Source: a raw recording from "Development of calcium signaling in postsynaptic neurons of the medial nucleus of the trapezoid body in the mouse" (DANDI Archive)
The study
The authors image calcium in MNTB neurons, auditory brainstem relay cells each driven by a giant glutamatergic synapse (calyx of Held), in slices from mice aged one day to three weeks. Receptor agonists or trains of electrical stimuli are given, to ask how calcium signalling through these receptors changes with age.

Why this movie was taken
It is one of many recordings across ages and drugs, not chosen for what it shows. The mouse is postnatal day 14 (hearing starts at about day 12), sex unrecorded. DHPG, a group I metabotropic glutamate receptor agonist, is applied in a run also testing the blockers MPEP and 'LY' (full name not given). Drug times, order and doses are not stored. Widefield GCaMP fluorescence brightens as calcium rises. Left: fluorescence, not corrected for bleaching. Right: dF/F against the first 40 s, roughly corrected for bleaching (dark grey no change, black -5.9%, white +17.8%); paired light and dark edges suggest movement, slowly darkening cells may be bleaching, and bands or uniform shifts may be optical. One in 4 raw frames is shown: 100 frames, about 12 s apart, 0 to 1190 s. Pixels are binned; motion is uncorrected. Scale not recorded; orientation may be altered.

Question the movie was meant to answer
Does calcium in these P14 cells change during the run with DHPG and the blockers, and if so when, in which cells and for how long?

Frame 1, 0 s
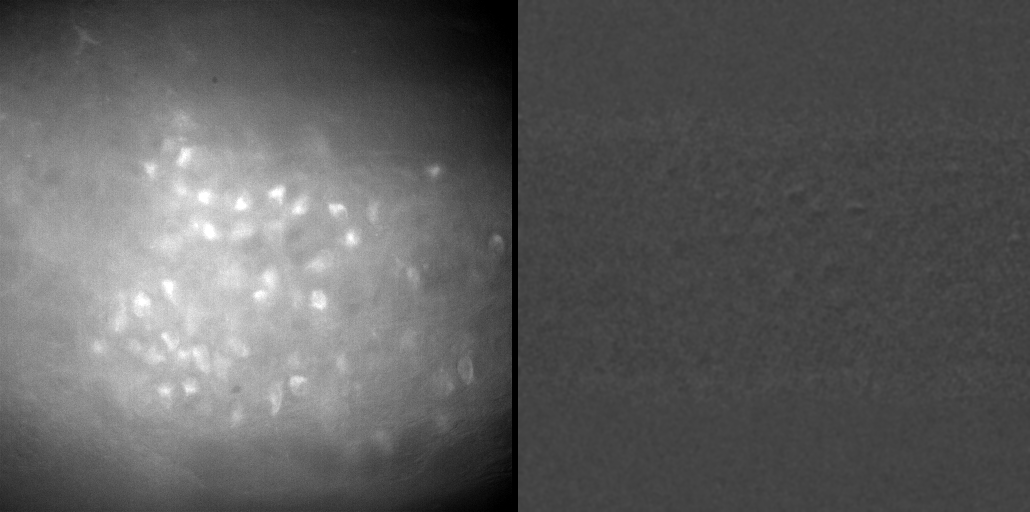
These are MNTB principal neurons, compact round relay cells that each receive one calyx of Held and normally turn its glutamate release into precisely timed inhibitory output to other auditory brainstem nuclei. That fast relay runs mainly on AMPA receptors. DHPG probes a slower route: group I metabotropic receptors (mGluR1 and mGluR5) couple through Gq to phospholipase C and IP3, which can release calcium from the endoplasmic reticulum and, in many neurons, also promotes calcium entry. MPEP blocks mGluR5; "LY" is probably an mGluR1 antagonist such as LY367385, so the pair could show which receptor carries any response. At P14, about two days after hearing onset, the question is how much of this signalling remains.

For now the cells are in their starting state. Several dozen GCaMP-expressing somata stand out above a diffuse glow, probably from neuropil and out-of-focus cells, and dF/F is almost flat, with no soma clearly departing from baseline. The brightest somata need not hold more calcium, since expression and depth also set brightness. A few cells toward the edge of the group show a bright rim around a darker centre, as expected when GCaMP stays out of the nucleus; many others look filled, which could reflect blur, strong expression or poorer health.

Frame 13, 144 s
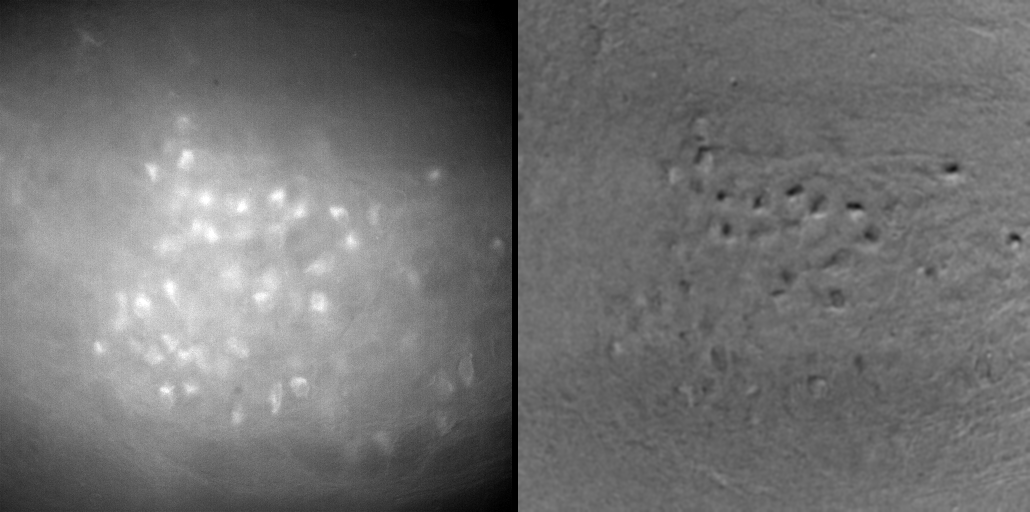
A rise in fluorescence shared across the slice begins at the end of this interval, but the principal neurons do not lead it. dF/F stays near zero among the cells until 132 s, then gains over 3% within 12 s, equally in cell-rich tissue and in the cell-poor tissue beside it. The somata gain no more than the tissue around them, whereas store release confined to GCaMP-rich cytoplasm should make them stand out. So abrupt and even a rise suggests something reaching or lighting the whole slice at once: a solution switch that may carry DHPG, added light, or calcium in diffuse neuropil and out-of-focus cells. Brighter excitation alone is less likely, because it should have raised the somata's contrast too.

Before that, the slice is settling. From about 48 s paired dark and light edges grow at many somata, as expected of cells carried slowly by drifting tissue. Some somata sharpen while the rimmed cell at the far edge fades, so focus is changing and its dimming cannot be read as falling calcium. The earlier rise in the dim tissue above and below the nucleus forms horizontal bands that come and go on their own, so it is probably optical.

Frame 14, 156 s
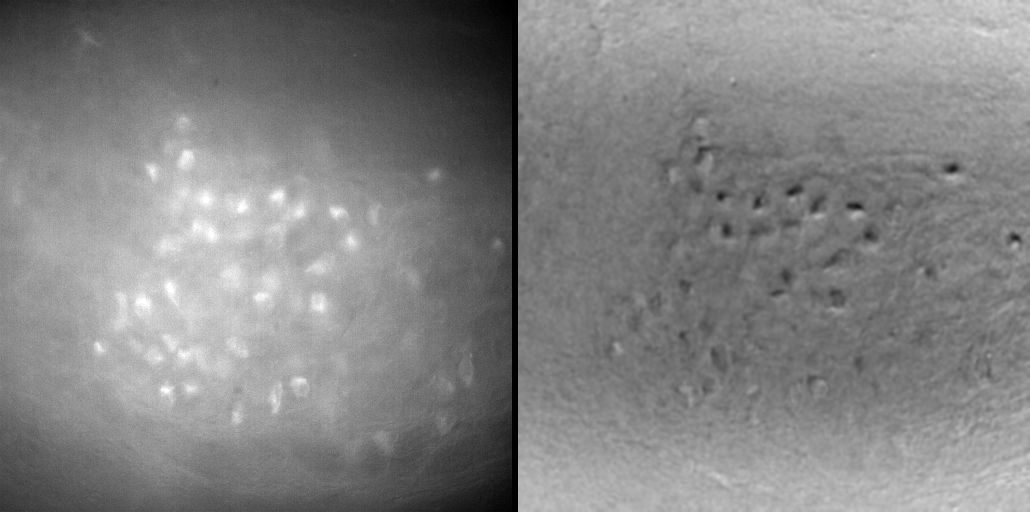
The shared rise continues, and the principal neurons still show no response of their own within it. The cell-rich tissue keeps what it gained at 144 s and adds about 1% more, while the dim tissue above and below catches up as its horizontal bands brighten. Taken together since 132 s, dim and cell-rich tissue have gained broadly similar amounts of light, though the cell-rich tissue is much brighter to begin with, and the somata gain what their immediate surroundings gain. Calcium release in GCaMP-rich somata should scale with GCaMP instead. An added, diffuse source therefore fits best: light carried by or accompanying a new solution, with diffuse neuropil calcium still possible.

Most other DHPG recordings from this dataset also brighten at about 130-170 s, so a scheduled solution change, possibly DHPG, is likely, though this file records no drug time. The somata keep the same paired edges as at 144 s, so movement does not explain the rise.

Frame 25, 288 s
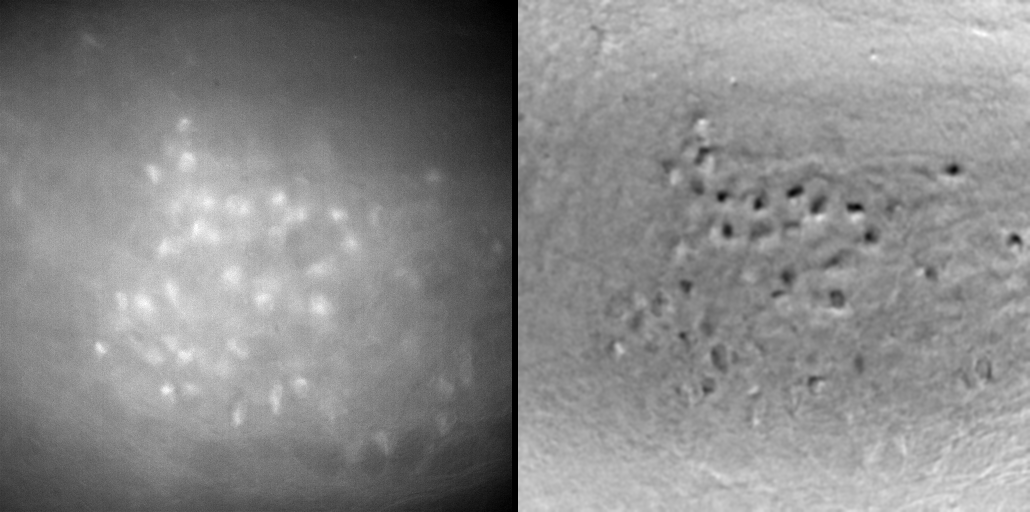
The slice holds its raised signal through 288 s, and the principal neurons still do not stand out within it. Among the cells dF/F settles at about 6%, a plateau lasting over two minutes. The dips at 216 and 264 s are nearly confined to the bands above and below the nucleus; the cell-rich tissue barely follows, so they do not interrupt the plateau. A maintained solution change fits this steadiness, and most other DHPG recordings from this dataset are raised over the same period. Calcium held up in diffuse neuropil could also do this, but the somata show no matching gain over their surroundings.

Meanwhile the paired edges at the upper somata deepen gradually, and in raw fluorescence many somata soften together. The rimmed cell at the cluster's far edge loses its clear dark centre as its neighbours blur, so defocus is likelier than GCaMP entering the nucleus of a failing cell. Somata that now look mostly dark with a pale fringe fit slow drift out of focus, perhaps with bleaching, rather than falling calcium. If DHPG is present, it evokes no large somatic response.

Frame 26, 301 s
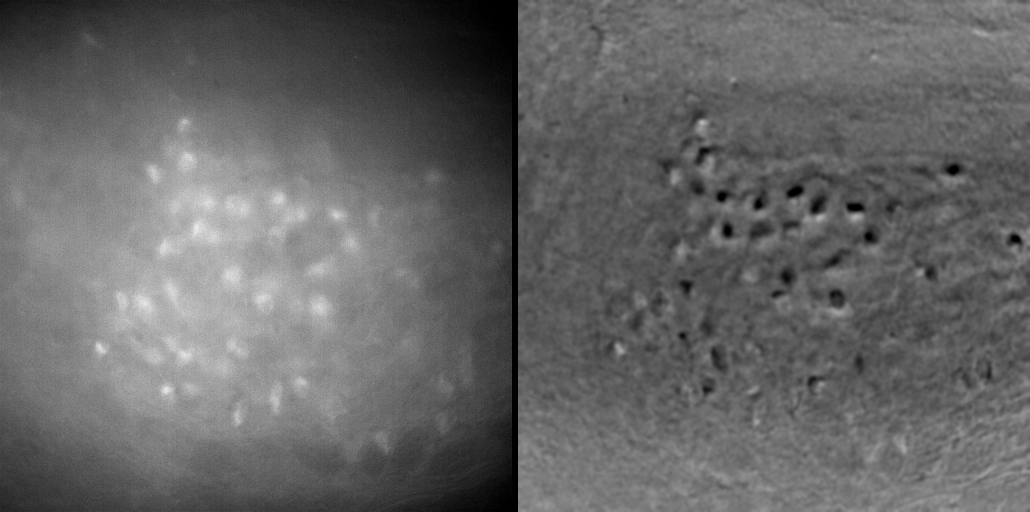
The plateau ends abruptly, and the principal neurons fall with the slice rather than ahead of it. Within 12 s dF/F among the cells drops from about 6.5% to 2.3%, some 155 s after the rise began. The dim tissue above and below loses a larger percentage because its baseline is low, but in absolute light the cell-rich tissue loses most. The somata lose no more than the tissue around them, so this is not calcium being pumped from their cytoplasm alone.

The timing resembles a washout: several other DHPG recordings from this dataset also start to fall at about 300-340 s. A solution leaving the bath could remove added light, or could end a calcium rise in diffuse neuropil; the spread across cell-poor tissue favours the first. The paired edges at the upper somata keep their shape and place, so the cells have barely shifted and have not individually lost calcium. DHPG has probably come and gone by now, though no recorded drug time confirms it.

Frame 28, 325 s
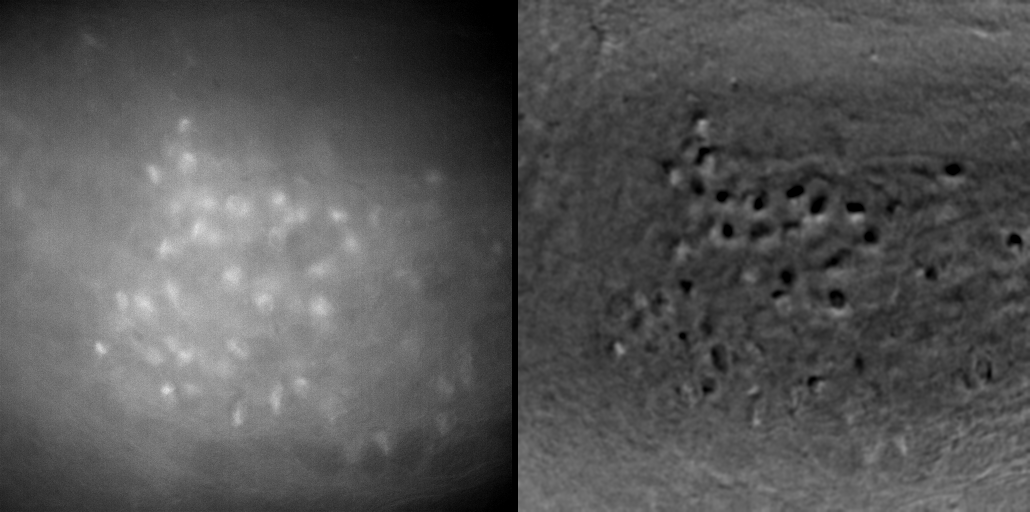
The shared signal finishes falling, and the principal neurons show no residual rise of their own. dF/F among and beside the cells is about 1% at 313 s and back at its starting level by 325 s, while the dim tissue beyond the nucleus stays slightly above it. The whole raised episode therefore lasted about three minutes, with most of its end within 12 s and a tail over the next 24 s, a course that would suit a solution washing out. The fall is equal in cell-rich and cell-poor tissue, which a signal from dozens of somata should not be.

The upper somata and isolated cells keep their paired edges, most with the dark side facing the same way, as expected if the tissue carries its cells along. Their cores are at or near the black limit, so a further drop or a small rise would be hidden there. If this episode was DHPG, P14 somata gave no response large enough to stand above the diffuse signal; blocked receptors, weak receptors and failed delivery all remain possible.

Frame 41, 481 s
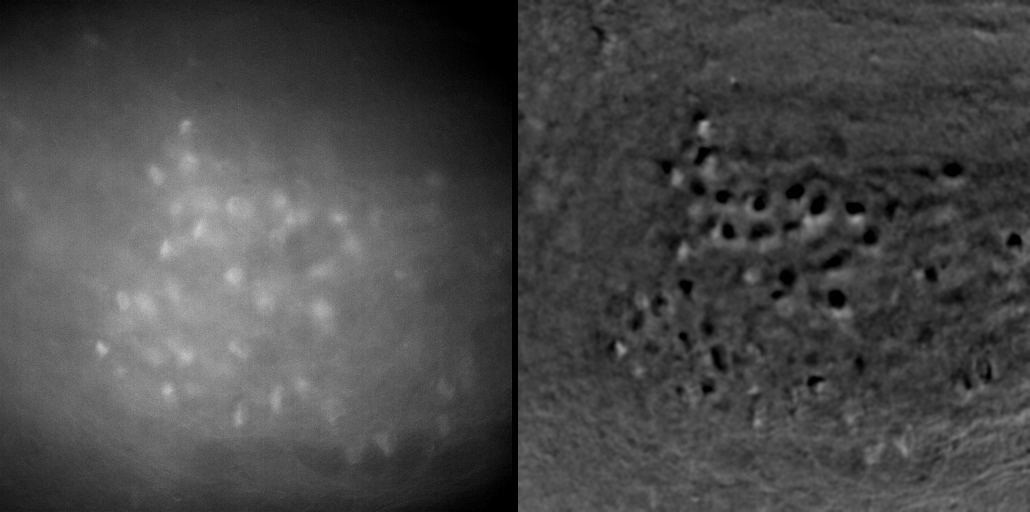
The principal neurons give no shared calcium response from 325 to 481 s, a quiet stretch after the raised episode, but one small spot needs following. Beside the bright cell at the cluster's outer edge, a faint soma-sized patch becomes clear around 433 s and strengthens to 481 s, with a weak counterpart in raw fluorescence. It lacks an obvious dark partner, so a slow calcium rise in one cell is possible. A deeper cell drifting into focus is likelier, because it emerges over a minute or more while nearby somata also change gradually, some growing darker with pale fringes. A central soma likewise comes to stand above its surroundings, also slowly.

Elsewhere, the tissue beyond the nucleus slowly loses most of its remaining excess dF/F, and raw fluorescence dims over cells and background alike. This fits bleaching that is not fully corrected, rather than neurons lowering calcium together. The upper somata's paired edges keep deepening slowly, so drift continues. Nothing here resembles a second application.

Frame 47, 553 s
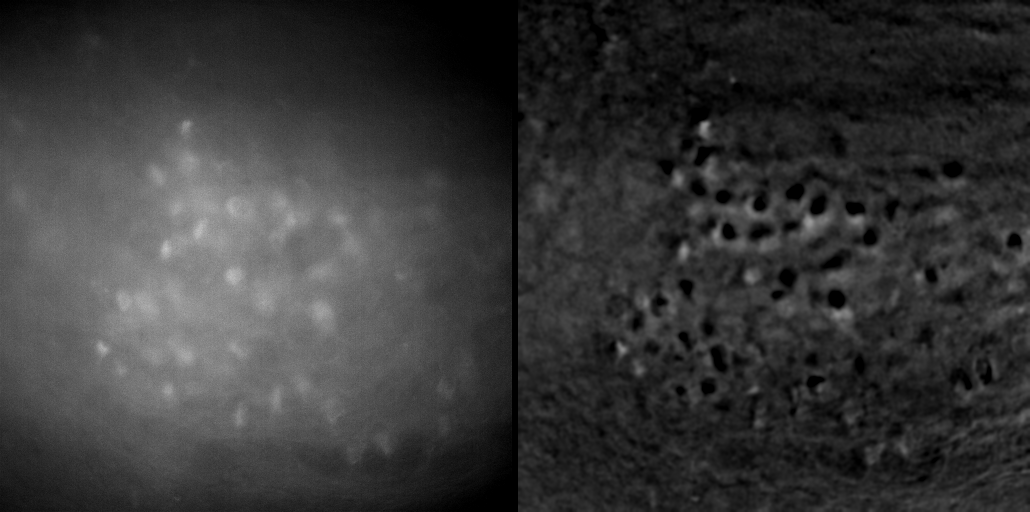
The principal neurons again show no shared calcium response. The strongest change is a stepwise loss of dF/F in the dim tissue beyond the nucleus: it drops at 505 s, partly recovers at 517-529 s, then reaches its lowest level here at 553 s, now below its starting level. Tissue among the somata falls only about 1%. These steps keep to horizontal bands above and below the cells, so they fit a banded optical fluctuation, with residual bleaching over the whole slice, better than neurons clearing calcium.

The small patch at the cluster's outer edge persists without a clear transient. The central soma also still stands above its surroundings as a whole. A sustained calcium rise in that cell is possible, but its outline sharpens in raw fluorescence while other somata remain blurred, so a shift in focus is likelier. The upper somata's paired edges change only slowly, and their black cores could hide further decreases.

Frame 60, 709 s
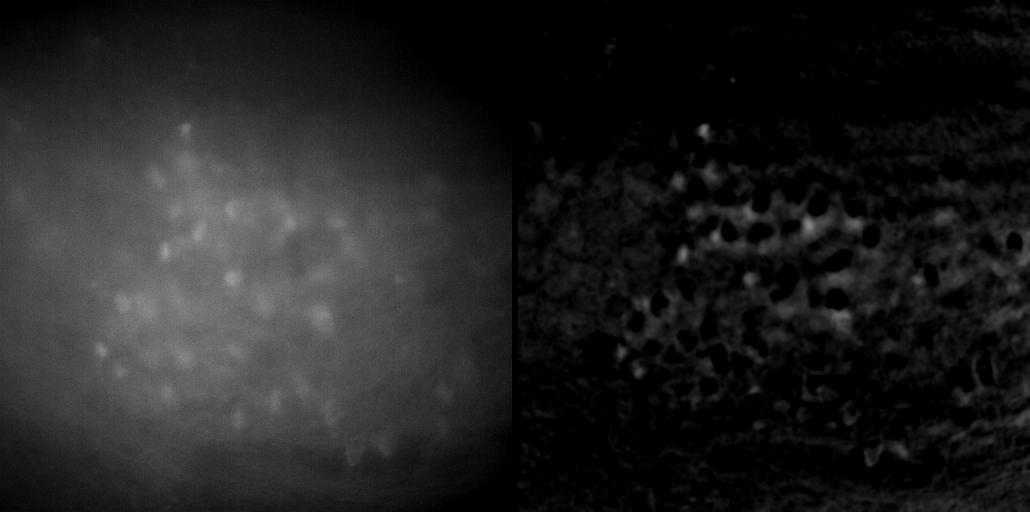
The principal neurons still show no shared calcium response between 553 and 709 s. dF/F among the cells drifts down from about -1.7% to -4.5% with only small interruptions, as expected if bleaching early in the run outpaced the straight-line correction. The dim tissue beyond the nucleus swings much more: it rises at 589 s and stays partly raised to 649 s, dips at 661 s, recovers, then drops to its lowest level yet at 709 s, almost entirely black. Because the swings are strongest in bands above and below the cells, they are optical rather than repeated calcium release and clearance.

The small patch at the cluster's outer edge and the central soma stay brighter than their surroundings through 697 s, with no onset or decay of their own. That steadiness fits a lasting focus change, though sustained calcium elevation cannot be excluded. At 709 s the cells jump about 2 pixels together after a still period, so their altered outlines there are movement, perhaps from handling of the bath.

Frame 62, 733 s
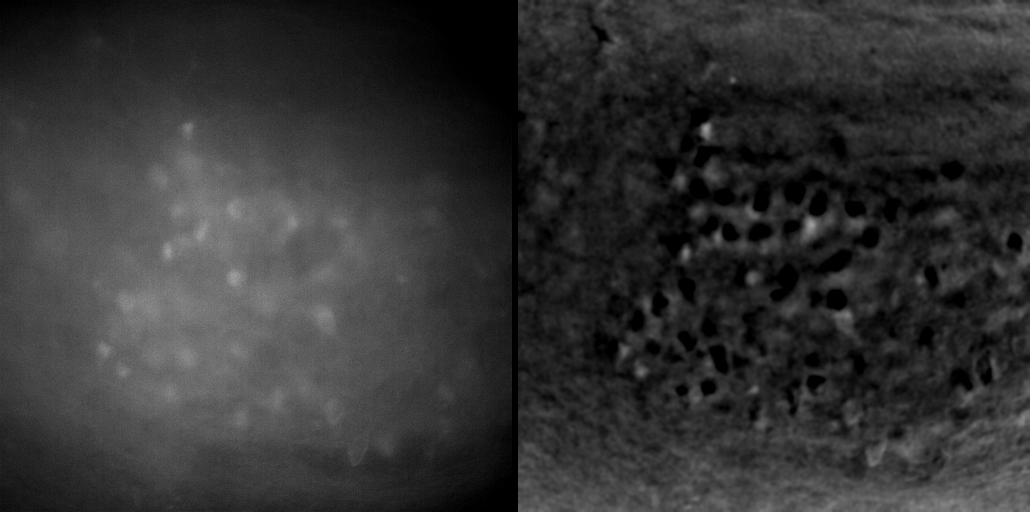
The principal neurons still show no calcium response of their own; over these 24 s the cells settle after their jolt and the shared signal begins to recover. dF/F rises sharply by 721 s and further by 733 s in the dim tissue beyond the nucleus, which was almost entirely black at 709 s. Most of that is the banded fluctuation returning. Among the cells the gain is only about 1.4%, too small and too diffuse to assign to release in the GCaMP-rich somata.

More somata now look like separate black bodies, but much of this comes from their surroundings rising back above the display's black limit, so it need not mean that they lost calcium. By 733 s many bright somata have settled slightly to one side of where they lay at 697 s, and new dark patches appear on the side they left, notably along the cluster's outer edge. A disturbance of the bath could both move the tissue and precede a change of solution, but that is a guess. No cell brightens on its own.

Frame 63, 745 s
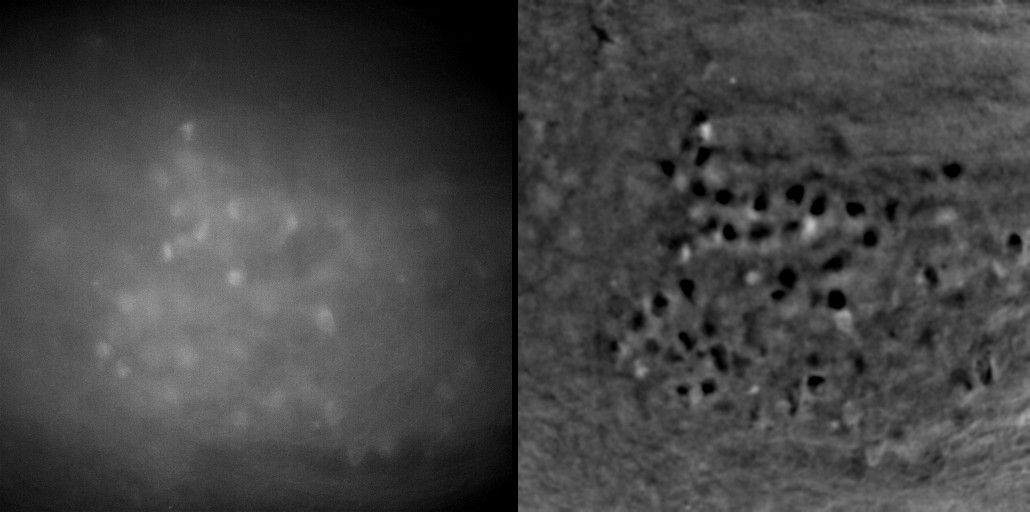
A second shared rise now appears, and as at 144 s the principal neurons do not lead it. Within 12 s dF/F among and beside the somata climbs about 3%, from -3% to its starting level, while the dim tissue beyond the nucleus gains only 1-2%. That pattern differs from the banded fluctuations, which favour the dim tissue, and repeats the form of the first episode. The somata gain no clear contrast over the tissue around them, so the source is again diffuse: added light accompanying a solution, or calcium in neuropil and out-of-focus cells. Other P14 and P7 recordings from this dataset of similar length also brighten from about 740-770 s, so a second scheduled application is likely, perhaps DHPG with or without blocker.

The black bodies shrink from their margins while most cores stay black, as expected if a shared signal rises over displaced cells. Several lower somata soften in raw fluorescence, so focus shifts a little too. The bright patches keep their places and lift with their surroundings. Whether this rise lasts will help judge it.

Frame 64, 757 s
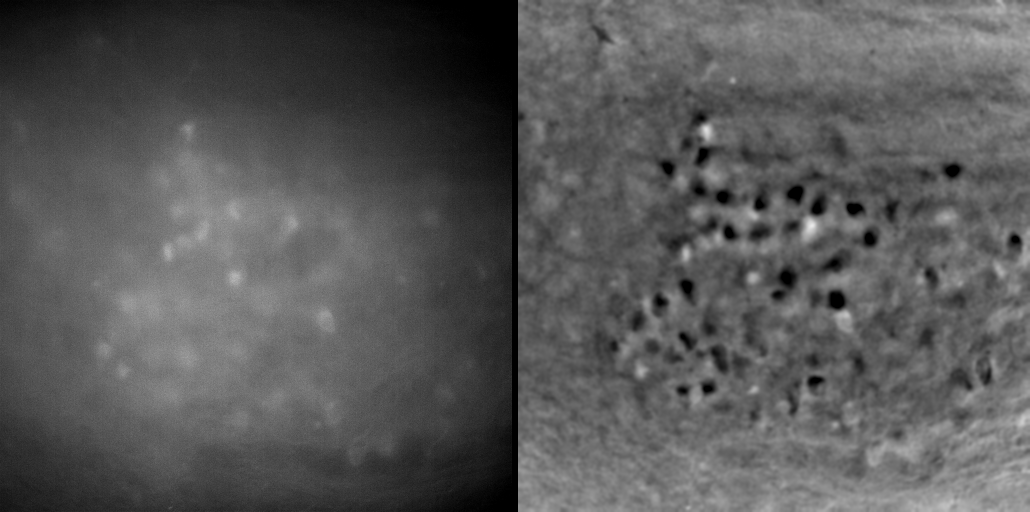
The second shared rise continues, and the principal neurons still show no calcium response of their own within it. dF/F among the cells gains another 2.4% in these 12 s, about 7% in all since 709 s. The dim tissue above and below the nucleus gains more in percentage terms, helped by its low baseline and the return of its bands. Cell-poor tissue beside the cluster rises as much as the cell-rich tissue, so the source again looks diffuse rather than somatic; a neuropil contribution could lie beneath it.

The black bodies shrink slightly at their margins but keep their positions and mostly black cores, so the cells have hardly moved and none shows a large whole-cell rise. The central soma and the patch at the cluster's outer edge gain little contrast over their surroundings, which gives no sign of fresh calcium release there. If this is a second application, its climb is slower than the first, which gained most of its height within 12 s.

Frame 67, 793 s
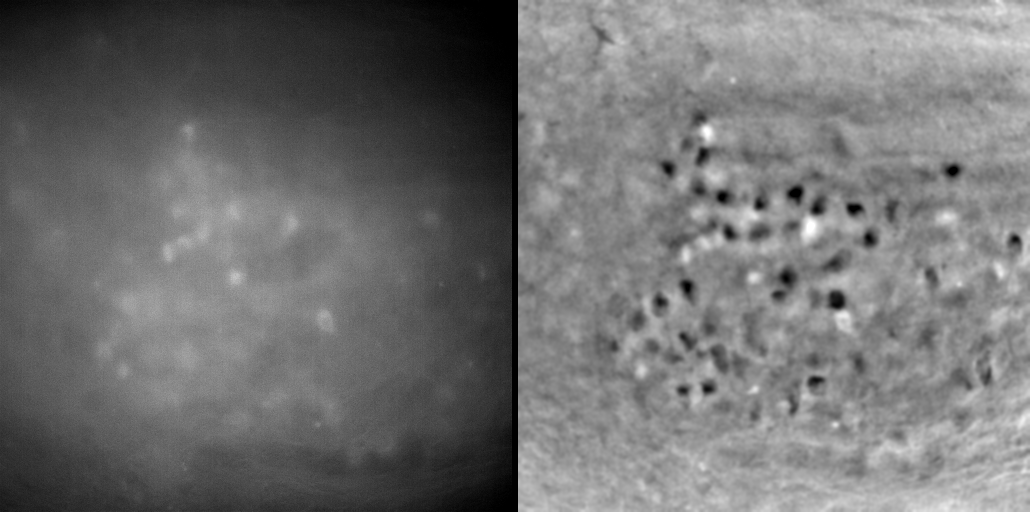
The second shared rise builds toward a plateau, still without a response that belongs to particular principal neurons. dF/F barely moves by 769 s, then climbs through 781 and 793 s to about 6% among the cells, the height of the first episode. The gain is similar in cell-poor tissue beside the cluster, among the somata and beyond the nucleus. Stronger excitation should have raised the somata's contrast over their surroundings along with the field, and that contrast does not clearly grow, so a diffuse added signal fits better. Neuropil calcium is possible, but it would have to rise just as strongly well outside the nucleus.

The bright upper somata and the central soma lift roughly with their surroundings and have no separate onset. Many black bodies shrink or turn grey in place, as expected if the shared signal lifts them back toward the display range; recovering calcium is not needed to explain it. A few lower somata soften in raw fluorescence, and a pale patch beyond the cluster fades, which points to a local focus shift.

